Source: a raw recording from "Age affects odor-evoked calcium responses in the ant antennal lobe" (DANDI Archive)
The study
The authors image odour-evoked calcium in the antennal lobe of living clonal raider ants (Ooceraea biroi) of two ages, about two weeks (nurse-like) and about two months (forager-like), and ask whether odour coding differs between them. Ants received five general odorants or two alarm pheromones, at 3% or 48% in paraffin oil, or the oil alone.

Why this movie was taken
It is one of many trials in the collection: a 61-day-old worker given 3% isopropanol, a general odorant, triggered from 2.4 to 7.4 s. GCaMP6s is in Orco-positive olfactory sensory neurons, whose axons end in the glomeruli; it brightens when calcium rises. Right antennal lobe, two-photon; up is lateral, right anterior, but the picture may be rotated or mirrored. Top row: mean of 4 planes 25-70 µm deep; bottom row: mean of 4 planes 85-130 µm deep. Left: fluorescence, contrast set separately per row. Right: smoothed change from the mean of the first 3 volumes (dark grey none, brighter a rise, black a fall). 40 volumes, 1.21 s apart, 0 to 47.18 s; 0.385 µm per pixel. Only 8 of 33 planes are used, so other glomeruli are missed. Planes are aligned in x and y only; depth shifts can give flicker or mottling, and bleaching slow dimming.

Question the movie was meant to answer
Does calcium in the antennal lobe change with this odour, and if so where, when and for how long?

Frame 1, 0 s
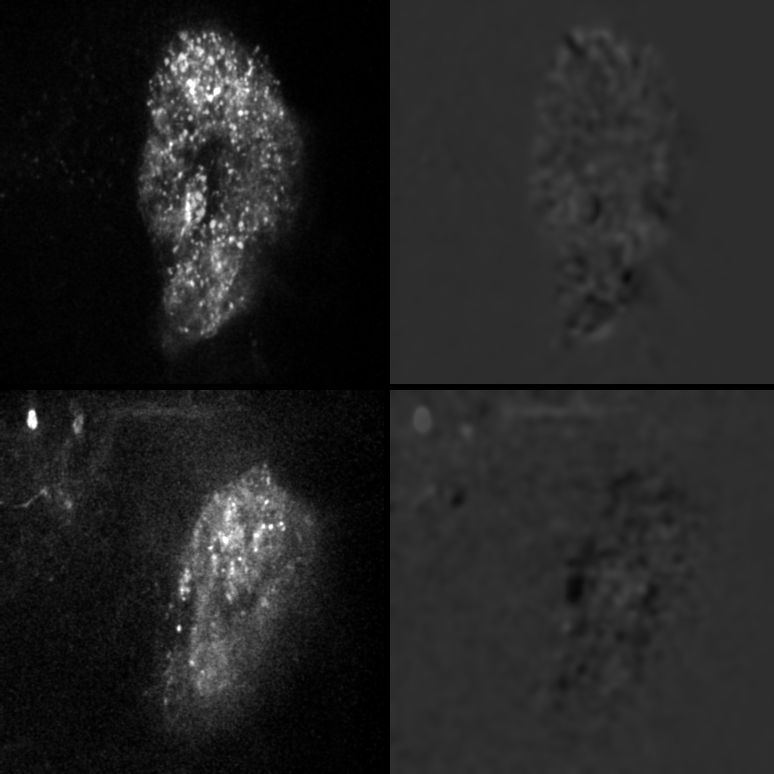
The olfactory sensory neurons of this ant's right antennal lobe are at rest, before the isopropanol arrives. Their cell bodies lie in the antenna, and only their axons reach the brain, ending in glomeruli where they synapse onto projection neurons and local interneurons. In insects generally, neurons expressing the same odorant receptor converge on the same glomerulus, so an odour is read out as a set of active glomeruli. Receptors pair with Orco to form cation channels; odour binding depolarises the neuron, spikes reach the terminals, and calcium enters. GCaMP6s reports that calcium on the presynaptic, input side.

Resting GCaMP6s already outlines the lobe. Dense bright puncta, probably axonal varicosities or indicator aggregates, fill the shallower neuropil around a dimmer core, while the deeper planes show patchier, streaked labelling that may include axon bundles. Two compact bodies and a fine process outside the deep lobe are also fluorescent; their identity is uncertain.

No glomerulus stands out in the change maps. The faint mottling fits noise or slight depth shifts, and this volume is itself part of the baseline. The test is whether weak isopropanol, from 2.4 s, recruits particular glomeruli in this forager-aged worker.

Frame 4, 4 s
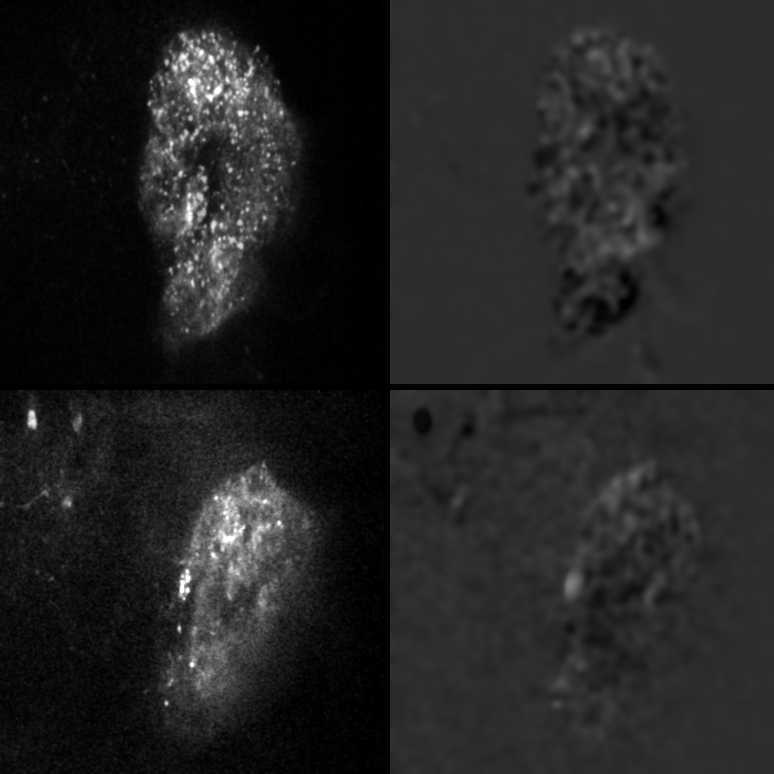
About 1.2 s after the isopropanol trigger, the sensory axons show no convincing glomerular response. Calcium entering the terminals of one receptor class should brighten a compact, rounded patch of neuropil. Instead, the shallower lobe mixes small rises and falls, with a rise near the narrowing and a fall in the lobe tip beyond it.

The deeper lobe brightens slightly along its border, and most strongly in a small cluster of puncta at its edge. That cluster was already climbing from a low point at 0 s, before odour could have acted, while the two bodies outside the lobe dimmed. Opposite changes at both depths, including outside the neuropil, point to the brain shifting in depth, perhaps because the ant moved, and carrying puncta into or out of the imaged planes.

A weak response could still be hidden in this mottling, or not have begun, since vapour must reach the antenna and GCaMP6s takes time to brighten. A patch that grows and persists during the odour would be better evidence.

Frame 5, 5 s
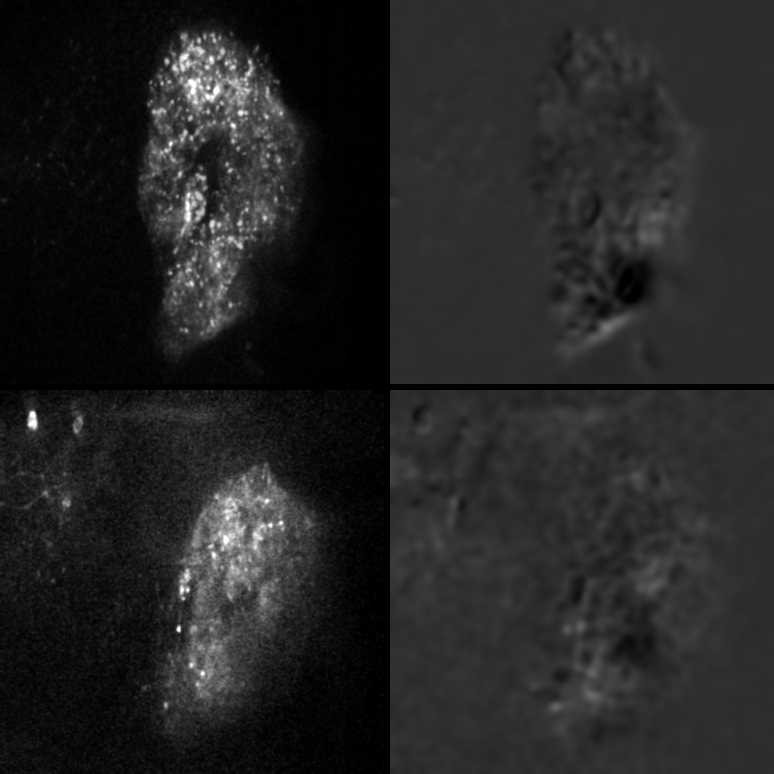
The sensory axons still show no clear glomerular response about 2.4 s after the trigger; the tissue appears to be moving instead. In the shallower lobe tip, a strong fall on one flank now sits beside a thin rise along the outer border. A glomerulus filling with calcium should brighten as a rounded patch, whereas a paired fall and edge-hugging rise is what a tip shifting or deforming would produce.

The earlier depth-shift reading gains support. The puncta at the deep lobe's edge have lost their rise, leaving adjacent light and dark slivers, and the two bodies outside the lobe have nearly returned to baseline. Such a rapid reversal argues against odour-driven calcium in those puncta.

Two small, diffuse rises remain possible candidates, one beside the shallower narrowing and one in the deep lobe. Both adjoin falling regions, so motion could explain them too. Real terminal activity should persist there once the puncta return to their resting pattern.

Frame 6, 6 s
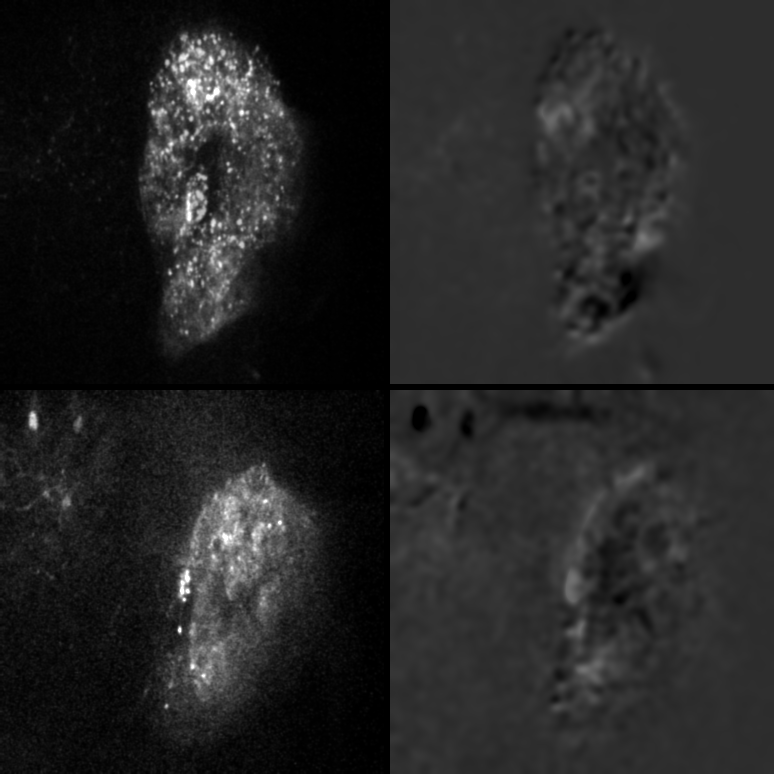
Calcium may now be entering the sensory terminals of one small region, about 3.6 s after the trigger. A patch roughly 15 µm across, on the shallower lobe's flank near the broad end, jumps from about 4% to 20% above baseline in one volume. Its bright varicosities and the dimmer tissue between them brighten together and largely keep their pattern, as calcium would make them do, and no strong fall sits beside it. One or a few glomeruli could account for it.

Faint, thin processes beyond the lobe, on the same side as the patch, brighten as well, raising the signal of that dim tissue by about a third. What these processes belong to is unknown, but the dark tissue on the lobe's opposite side rises far less.

The lobe also shifts in depth again: the two bodies outside it and a faint band beside them dim, while the deep border and edge puncta brighten, much as at 4 s. The rise beside the narrowing adjoins the dimmed tip and could be motion, and the deep interior candidate from 5 s has faded. A single volume during movement cannot settle whether isopropanol drove the patch.

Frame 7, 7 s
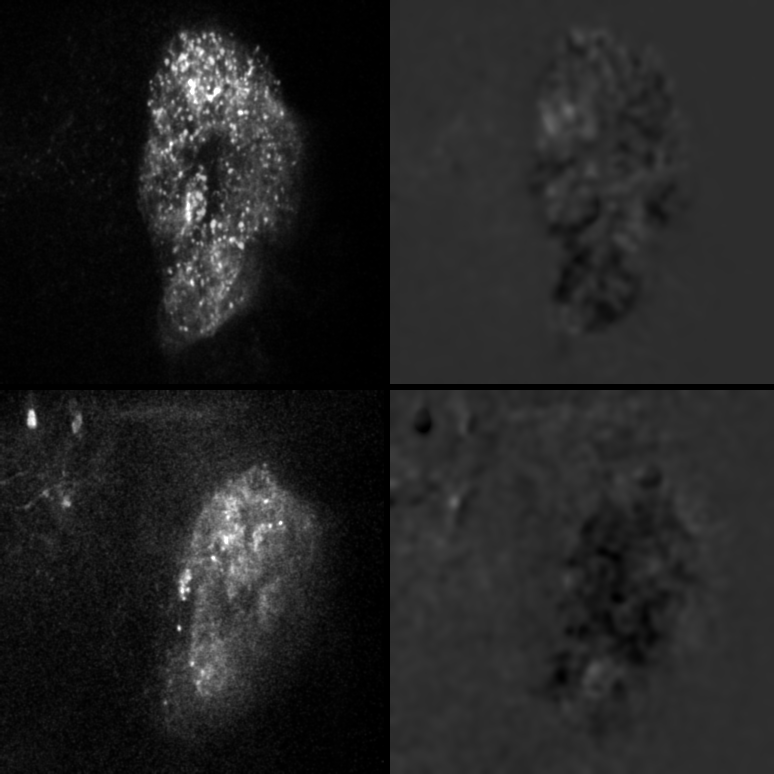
The receptor axons of the flank patch are probably responding to the isopropanol, just before the odour trigger ends. The patch still stands about 17% above baseline while the band and one body outside the deep lobe have swung back to theirs, and its varicosities keep their resting pattern while brightening. A rise caused by displaced tissue should have followed that swing. The faint processes beyond the lobe also stay raised by nearly a third. The rise beside the narrowing has disappeared, which favours motion for that candidate.

In the deep lobe, the border and edge puncta have lost their rise, another reversal typical of shifting tissue. Yet the interior fall has spread. Depth change or deformation probably explains much of it; presynaptic inhibition by local interneurons, known in flies (PMC4994068), can reduce terminal activity, but this frame cannot show that. A small rise at the deep lobe's narrow end also remains, fainter than at 6 s and next to dark spots, so it is a weaker candidate.

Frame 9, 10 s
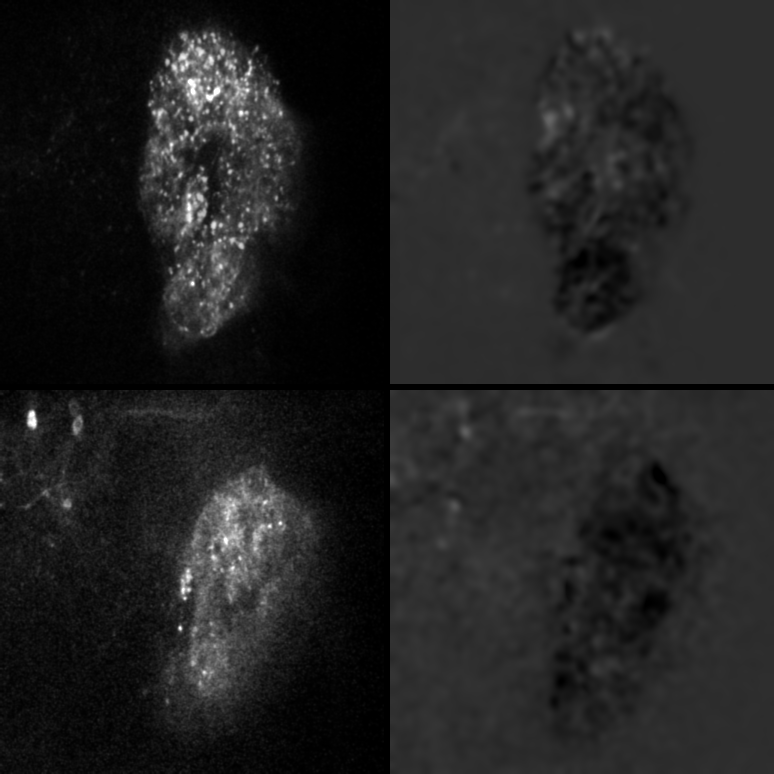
The receptor axons at the shallower lobe's flank keep part of their raised calcium after the odour trigger closes, which fits a weak isopropanol response. The patch falls to about 12% above baseline by 8 s and holds there at 10 s, while the rest of the shallower lobe dims by several percent around it. It has now lasted four volumes while its surroundings changed. Lingering vapour and GCaMP6s's slow decay could both outlast the trigger, and in flies a 5 s odour can leave terminal calcium raised for tens of seconds (PMC3226658). The faint processes beyond the lobe also remain raised, by about a fifth. The deep narrow-end rise has gone; its timing was similar, but it sat among shifting puncta. A faint rise beside the shallower core is building and is still too weak to call.

The falls persist: the shallower tip is darker throughout, and the deep fall now reaches the broad end. The bodies outside have recovered, so a uniform depth shift no longer explains this. Local deformation or tilt is likeliest, though bleaching or reduced terminal calcium remains possible.

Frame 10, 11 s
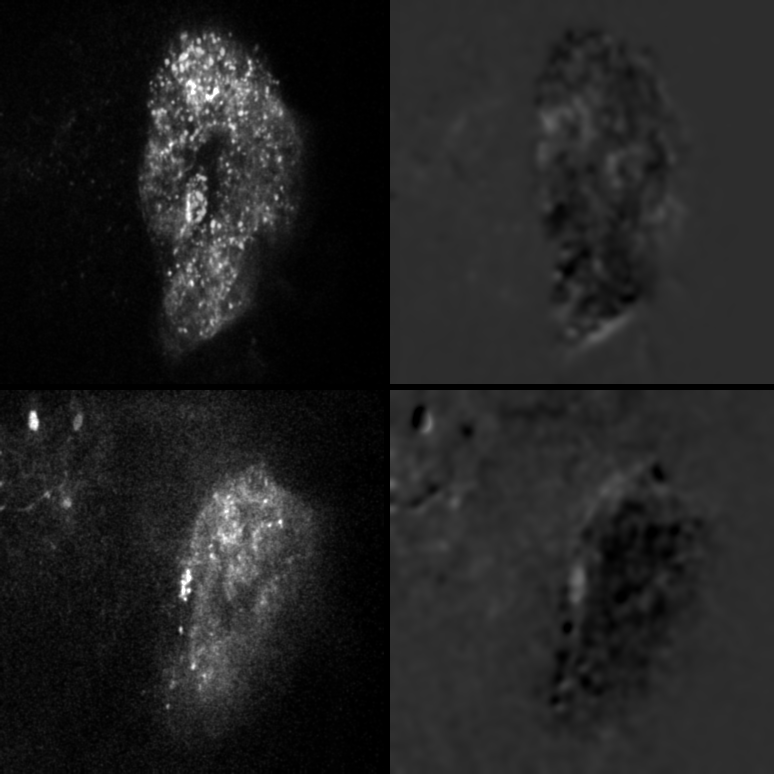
The lobe has moved again, about 4 s after the trigger closed, yet the flank patch's sensory terminals remain about as bright as before. The patch holds at roughly 11% above baseline through the new displacement, which is hard to explain by tissue moving in and out of the planes. The thin processes beyond the lobe also stay raised by about a quarter. A weak, lasting response to isopropanol is therefore still the likelier reading, though airflow or movement of the ant cannot be excluded as the trigger.

Elsewhere movement dominates. The deep border and edge puncta have brightened once more while the interior stays dim, as at 6 s. Outside the neuropil, one compact body shows a dark side beside a bright side, and the fine process is similarly edged, so this tissue has shifted sideways as well, which calcium would not do. The thin rise along the shallower tip's outer border has strengthened while the fall inside the tip has become patchy, again fitting displacement or deformation.

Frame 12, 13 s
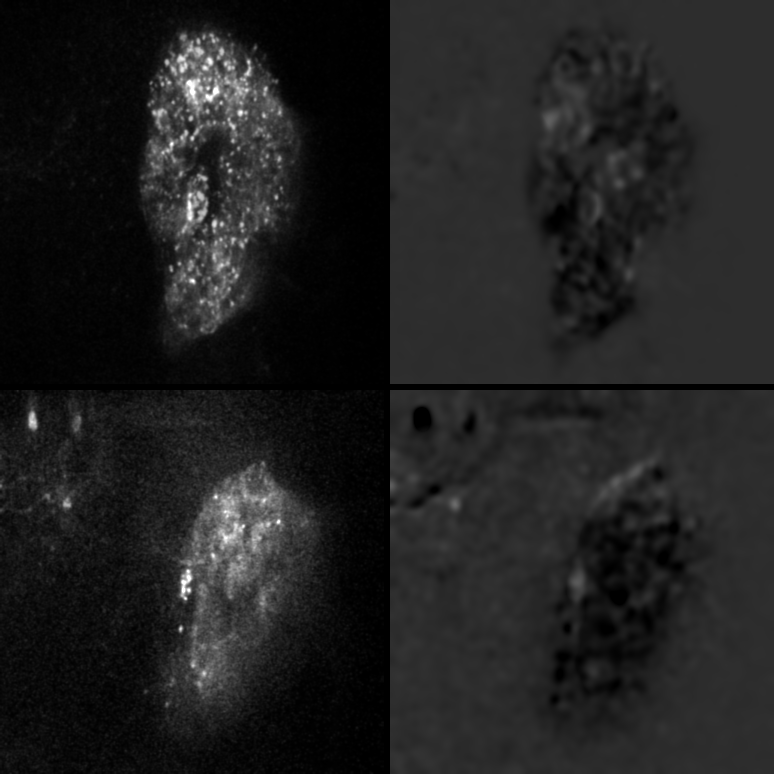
The antennal lobe swings back close to its resting position at 12 s and is displaced again by 13 s, while the flank patch's sensory terminals barely change. The bodies and band outside the neuropil, the deep border and the edge puncta all nearly recover, then the bodies and band dim and the border brightens, as at 11 s. These swings come at uneven intervals and suggest repeated movement of the ant or brain, though its source is not visible.

The near-rest volume is the fairest view of the terminals. The flank patch survives it at about 10% above baseline and is the same at 13 s, so it does not depend on the lobe's position, which supports real calcium. The thin processes beyond the lobe behave differently, falling back almost to baseline by 13 s; if both follow the odour, they clear calcium faster or stop firing sooner. The rise beside the core appeared only after the trigger closed and has stayed near 10% since 11 s, a poorer match to brief odour drive; slow deformation could contribute.

The deep interior fall weakens at 12 s without vanishing, so motion explains only part of it; bleaching, drift or lower calcium could explain the rest.

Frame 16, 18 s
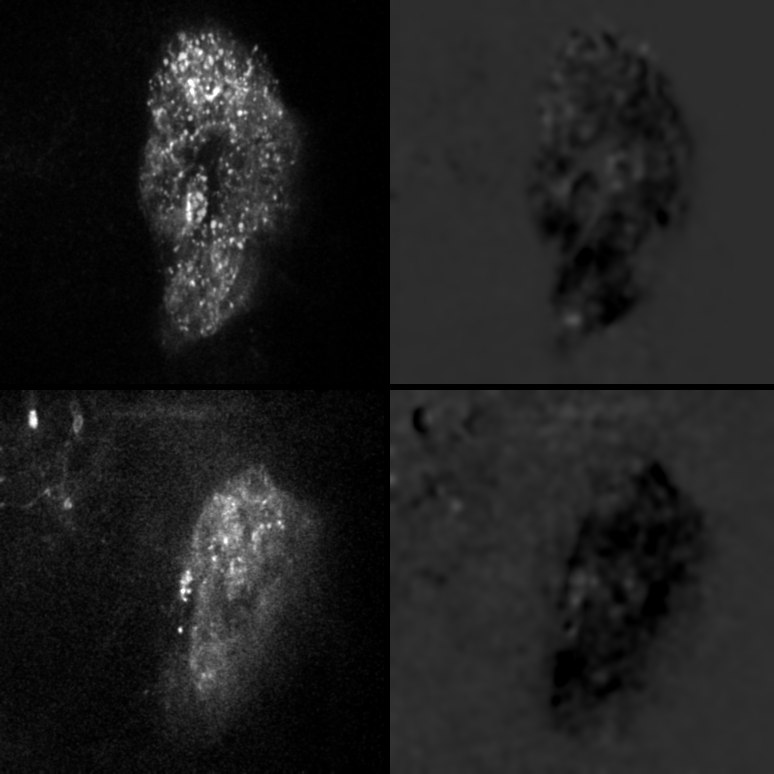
The flank patch's sensory terminals lose their raised signal, about 11 s after the trigger closed. The patch declines slowly to 7% above baseline at 15-17 s and reaches baseline at 18 s, as the whole shallower lobe dims. Such a slow decay after an abrupt rise fits calcium clearing from weakly driven terminals, although bleaching and the lobe's changing position also shape the last step. The core-side rise lasts to 17 s and then roughly halves. The thin processes beyond the lobe have dropped below baseline, so their calcium had gone earlier.

In the deep lobe, the edge puncta brighten through 15-16 s and then fade, the border loses its rise, and the fall extends along the far flank. The bodies outside nearly recover at 16 s while those puncta stay raised, so the parts of this tissue do not move rigidly together. By 18 s a thin process appears more clearly below one body, consistent with other tissue entering the imaged planes.

A small rise at the shallower tip's end is clear at 16-17 s and weaker by 18 s. It borders a deepening fall and comes late, so displaced puncta are likelier than odour-driven terminals.

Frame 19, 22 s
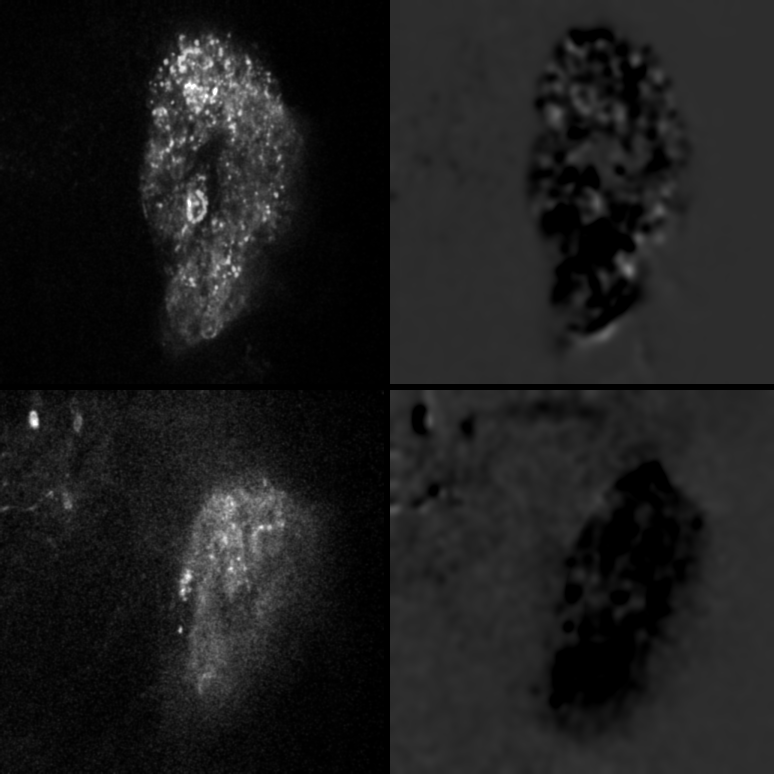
The whole antennal lobe is abruptly displaced in depth by 22 s, nearly 15 s after the trigger closed, so the sensory terminals can no longer be compared fairly with their baseline. After a smaller excursion at 19 s and a partial return at 21 s, many shallow puncta vanish within one volume. The bright cluster beside the core resolves into a ring, and a small ring appears at the tip; their identity is unclear. Falling calcium would dim existing varicosities, not replace them with different structures, and bleaching would not act this suddenly.

The deep lobe now falls almost throughout, its edge puncta included, and both outside bodies and the faint band beyond it dim as well. Earlier shifts brightened those puncta, so this one is larger or differently directed. The shallow rises, a crescent along the tip's end and spots on the flank near the narrowing, adjoin strong falls and fit displaced tissue rather than late isopropanol activity.

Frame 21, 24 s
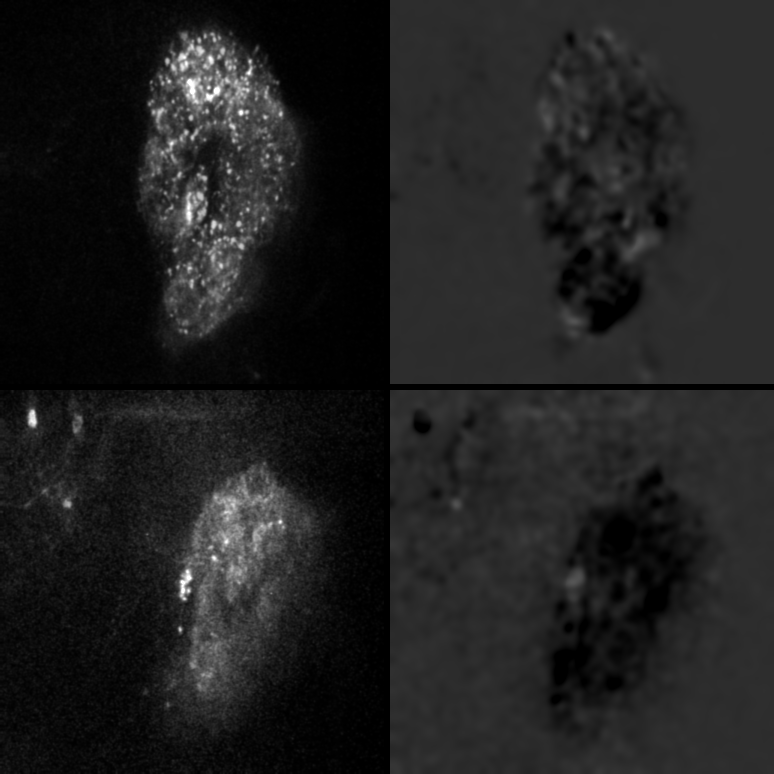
The antennal lobe moves most of the way back toward its resting position by 24 s, so the sensory axons at 22 s had been displaced rather than emptied of calcium. The deep lobe recovers first: at 23 s its edge puncta are bright again while the shallower neuropil still shows the ring and broad falls. One volume later the shallow puncta reappear and the ring gives way to the brighter, filled cluster. If the planes are scanned in depth order, the tissue may have moved back partway through the 23 s volume, though uneven deformation could also explain the lag.

Recovery is incomplete. The shallower tip stays strongly reduced along one flank, the deep interior is still low and one outside body remains dim, which suggests a tilt or residual depth offset. The rise beside the narrowing recurs with this movement, as displaced tissue would. The flank patch shows only about a 4% rise, far below its 20% peak at 6 s, so a small displacement or a remnant of the earlier response could explain it; it neither repeats nor undercuts the rise seen during the odour.

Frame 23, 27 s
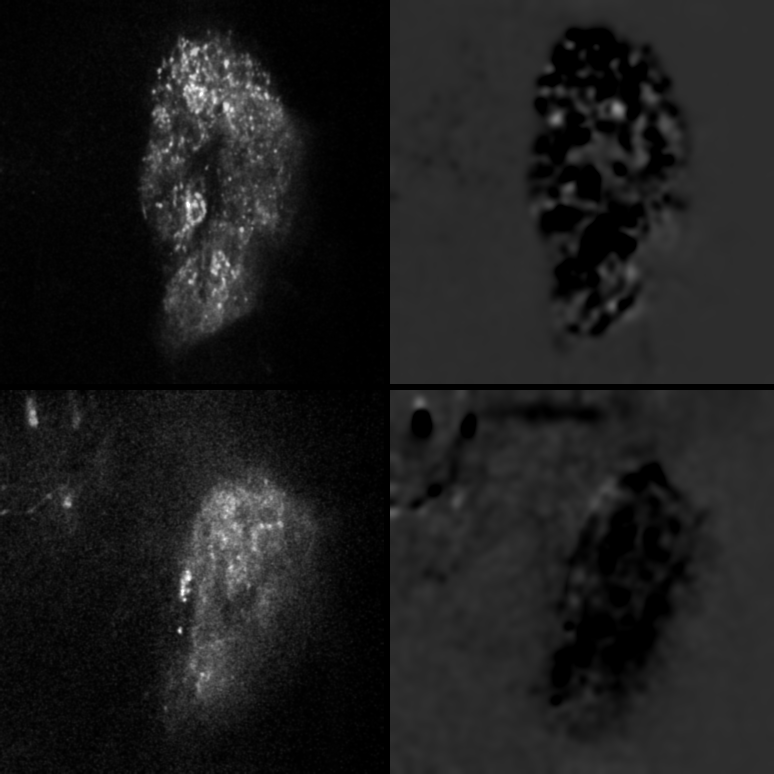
The antennal lobe makes a second large excursion in depth, so the sensory terminals again leave the compared planes rather than losing their calcium. At 25 s the shallower lobe still resembles its resting pattern, its tip less reduced, yet in the deeper planes both outside bodies and the band beyond the lobe have already dimmed. By 27 s the shallow puncta vanish too, and the ring beside the core returns, as at 22 s. Deep planes also led the recovery at 23 s; leading in both directions favours shallow-first scanning, with each movement falling mid-volume, over uneven deformation.

The recurring ring marks a fixed structure at another depth, possibly a glomerulus rimmed by sensory axons, since in hornets these enter through the glomerular outer layer (PMC5469875). Small bright spots near the broad end, one at the earlier flank patch, appear among strong falls about 19 s after the trigger closed. Here the resting pattern itself is lost, so displaced puncta explain them; at 6-10 s the flank patch kept its pattern while brightening, and the two events are not alike.

